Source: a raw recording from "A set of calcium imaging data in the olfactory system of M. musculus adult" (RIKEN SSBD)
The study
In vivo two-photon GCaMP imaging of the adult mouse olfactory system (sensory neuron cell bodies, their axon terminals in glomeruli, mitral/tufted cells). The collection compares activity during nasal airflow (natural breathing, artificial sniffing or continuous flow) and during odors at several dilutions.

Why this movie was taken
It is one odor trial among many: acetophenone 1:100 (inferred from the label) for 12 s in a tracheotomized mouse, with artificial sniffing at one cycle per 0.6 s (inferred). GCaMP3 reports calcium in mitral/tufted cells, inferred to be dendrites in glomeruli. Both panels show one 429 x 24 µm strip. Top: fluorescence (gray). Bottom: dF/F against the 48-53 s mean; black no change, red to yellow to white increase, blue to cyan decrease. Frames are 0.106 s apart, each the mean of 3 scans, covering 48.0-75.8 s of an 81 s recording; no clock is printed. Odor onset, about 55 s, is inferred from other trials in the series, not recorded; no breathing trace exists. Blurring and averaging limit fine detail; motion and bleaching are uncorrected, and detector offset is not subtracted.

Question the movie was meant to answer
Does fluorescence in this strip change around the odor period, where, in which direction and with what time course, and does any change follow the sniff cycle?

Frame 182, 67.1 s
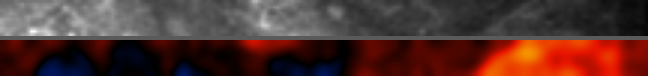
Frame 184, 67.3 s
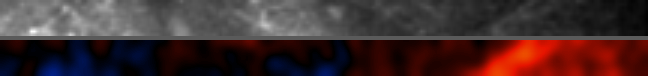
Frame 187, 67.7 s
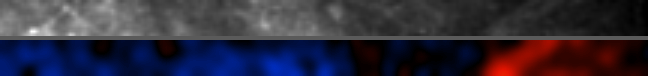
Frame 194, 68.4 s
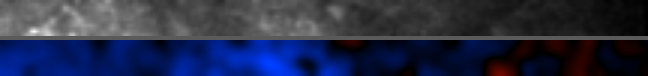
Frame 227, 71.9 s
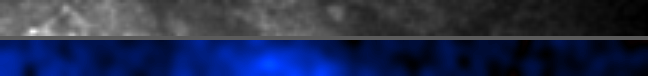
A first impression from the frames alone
Post-odor undershoot follows each region's airflow drive, not the size of its odor response. Seen: after 67.1 s the undershoot is deepest (about 16% below baseline) in the block with the largest pre-odor airflow beat (11%). It is present in the brightest neuropil (6% beat), and slight or absent in the outer region (2-3% beat), which had the largest odor response. Where airflow drove the tufts, level and beat fall together and partly recover together from about 73 s. Inference: an after-hyperpolarization or depression that scaled with each tuft's own calcium load predicts the opposite order. The tissue behaves as if airflow drive itself were turned down for several seconds. Causes could be airflow-sensitive axons adapted or presynaptically inhibited, shared inhibition acting on an ongoing drive, or nasal flow truly lower after the odor valve switched. The earlier notes do not consider the last option. A floor effect is a further possibility: tissue with little resting airflow drive has little to lose.

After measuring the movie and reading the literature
After odor, airflow-driven glomeruli dip the most
In one strip of one mouse's olfactory bulb, calcium in smell-relay neurons fell below its starting level for several seconds after a 12-second odor, and the fall was deepest where plain airflow had driven the tissue most, not where the odor had excited it most; why is untested.

The tests that would settle the cause (blank valve switches, a nasal pressure trace, sensory-axon imaging) could not be run. What follows is a firm pattern in one strip of one mouse with one odor, seven regions (perhaps four to six glomeruli) in four technical repeats, and an inferred cause.

Mitral/tufted dendrites here beat with each artificial sniff of plain air, period 0.60 s. The beat is strongest at 110-225 µm (about 12%), moderate on the left (6-9%) and weak on the right (2-5%). Acetophenone excites a different map: the outer right region rises 55%, while 30-95 µm rises 5%.

At about 67 s, when the odor ends, fluorescence falls below its starting level and stays low for several seconds. The region with the larger airflow beat dips more in 78 of 84 region pairs across the four trials; for odor response it is 41 of 84, chance. Bin-wise correlation with beat is 0.86-0.94, and beat still counts after brightness and odor response are held constant (0.78-0.87). The beat itself shrinks in 28 of 28 region-trials and is larger again by 73-76 s in 28 of 28. The first reader's pattern is therefore confirmed, except that the outer region is not exempt: its dip is small like its beat, and a slow odor tail hides it.

Proportionality is loose. Dip per unit beat is about twofold at 30-95 µm and as low as 0.5 at 240-320 µm. In trial 1 odor response and beat cannot be separated within the left block. Brightness keeps a share of its own (0.30-0.62).

An after-effect of each tuft's own odor calcium is unlikely as main cause. A neural cut in airflow drive is favored, about even odds, because sniff phase holds within 10 degrees in the central regions and a small spot near 200 µm is active or spared just after offset in three of four trials. Against it, phase at 30-95 µm is delayed 23-44 degrees in all four trials, and one shared time course explains 96-99% of the variance, as a true flow drop could produce.

Processing could not create the order: three-scan averaging and 4 µm blur are small against the sniff period and 20-70 µm regions, the gray panel gives the same dips, and offset-free ratios agree. Blur makes bins non-independent, out-of-focus light may share signal, and the excerpt ends before full recovery. Shifts stay below half a pixel; focus is not fully excluded.

Nearest opened paper: PMC8059884, where suppression reflects lowered ongoing drive. Left as new is the ordering by airflow beat. The probable source paper could not be read.

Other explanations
1. Lower nasal flow or pressure after the valve switches (about 28%). Predicts shared loss of level and beat, near rank-1 time course, and possibly the phase delay at 30-95 µm; all seen. Against: no phase shift in the central regions, unequal beat loss, recovery over more than 8 s. Not excluded.
2. After-effect scaled by each tuft's own odor calcium (about 8% as main cause). Against: 41 of 84 pairs, i.e. no ordering by odor response; dip/odor spans more than 10-fold. For: inside the left 225 µm odor response also correlates with dip (0.60-0.91), and in trial 1 the two partials are similar (beat 0.56, odor 0.48); in trials 2, 4, 5 beat wins (0.70, 0.76, 0.56 against 0.16, -0.25, 0.03). A local contribution stays possible.
3. Floor or shared scale (contributor, about 40%): tissue with more tonic active signal has more to lose. Partial r 0.78-0.87 for beat after brightness and odor shows brightness alone is not enough, but brightness keeps its own partial of 0.30-0.62. A uniform cut in activity acting on unequal tonic levels would look the same.
4. Focus, motion, bleaching (about 3%). Shifts <=0.4 pixel, sharp onset at odor offset, partial recovery. Against dismissal: texture contrast at 110-225 µm falls to 0.64-0.78 after odor and part remains at 74-75.8 s (0.71-0.84); loss of active bright processes would do this too.
5. Out-of-focus light from neighbors could lend part of the dip to 30-95 µm; untested.
6. Slow GCaMP3 decay masks the outer dip (contributes). The remaining few percent is unassigned.

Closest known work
Nearest, opened (passages): PMC8059884, glutamate and calcium imaging of mitral/tufted dendrites. Same: suppressive calcium responses nearly always come with reduced glutamate; axon adaptation, receptor-level inhibition or inhibition of ongoing external tufted drive offered. Left as new: ordering of the post-odor dip by pre-odor airflow beat rather than odor response, with matching beat loss.
PMC13116878 (opened, passages): uneven resting glomerular activity partly driven by airflow. Differs: no post-odor beat loss in passages read.
PMC7378796 (opened, passages): respiration locking of axons and mitral/tufted cells; no post-offset scaling in passages read.
PMC3027679 (opened, one passage): imposed nasal flow patterns rat mitral/tufted cells; relevant to the flow rival.
PMC3610170 (opened, passages): sniff changes can make apparent offset responses; supports the flow rival.
PMC4672005 (opened, passages): adaptation of odor responses, not of airflow drive.
PMC8369031 (opened, passages): adaptation review; nothing on airflow in passages returned.
PMC3578271 (not opened; abstract): juxtaglomerular neurons code odor offset; relates to the spot.

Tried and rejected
Own-load as main cause: odor response orders dip at chance, 41 of 84 pairs. Brightness alone: partials keep beat. Smooth-map coincidence: circular shifts never reached observed r (0 of 35 per trial), and seven-region permutation p 0.0004-0.005. Window choice: 71.5-73.9 s gives beat r 0.88-0.97, odor -0.17 to -0.31; initial odor peak instead of mean gives -0.10 to -0.65. Offset: offset-free ratios. Motion: <=0.4 pixel in all four trials. Withdrawn: regional trough timing as independent evidence against a flow change, because the spot may explain it. Not decided: focus by texture contrast; right side alone (beat r 0.44-0.79) is weaker than the whole strip.

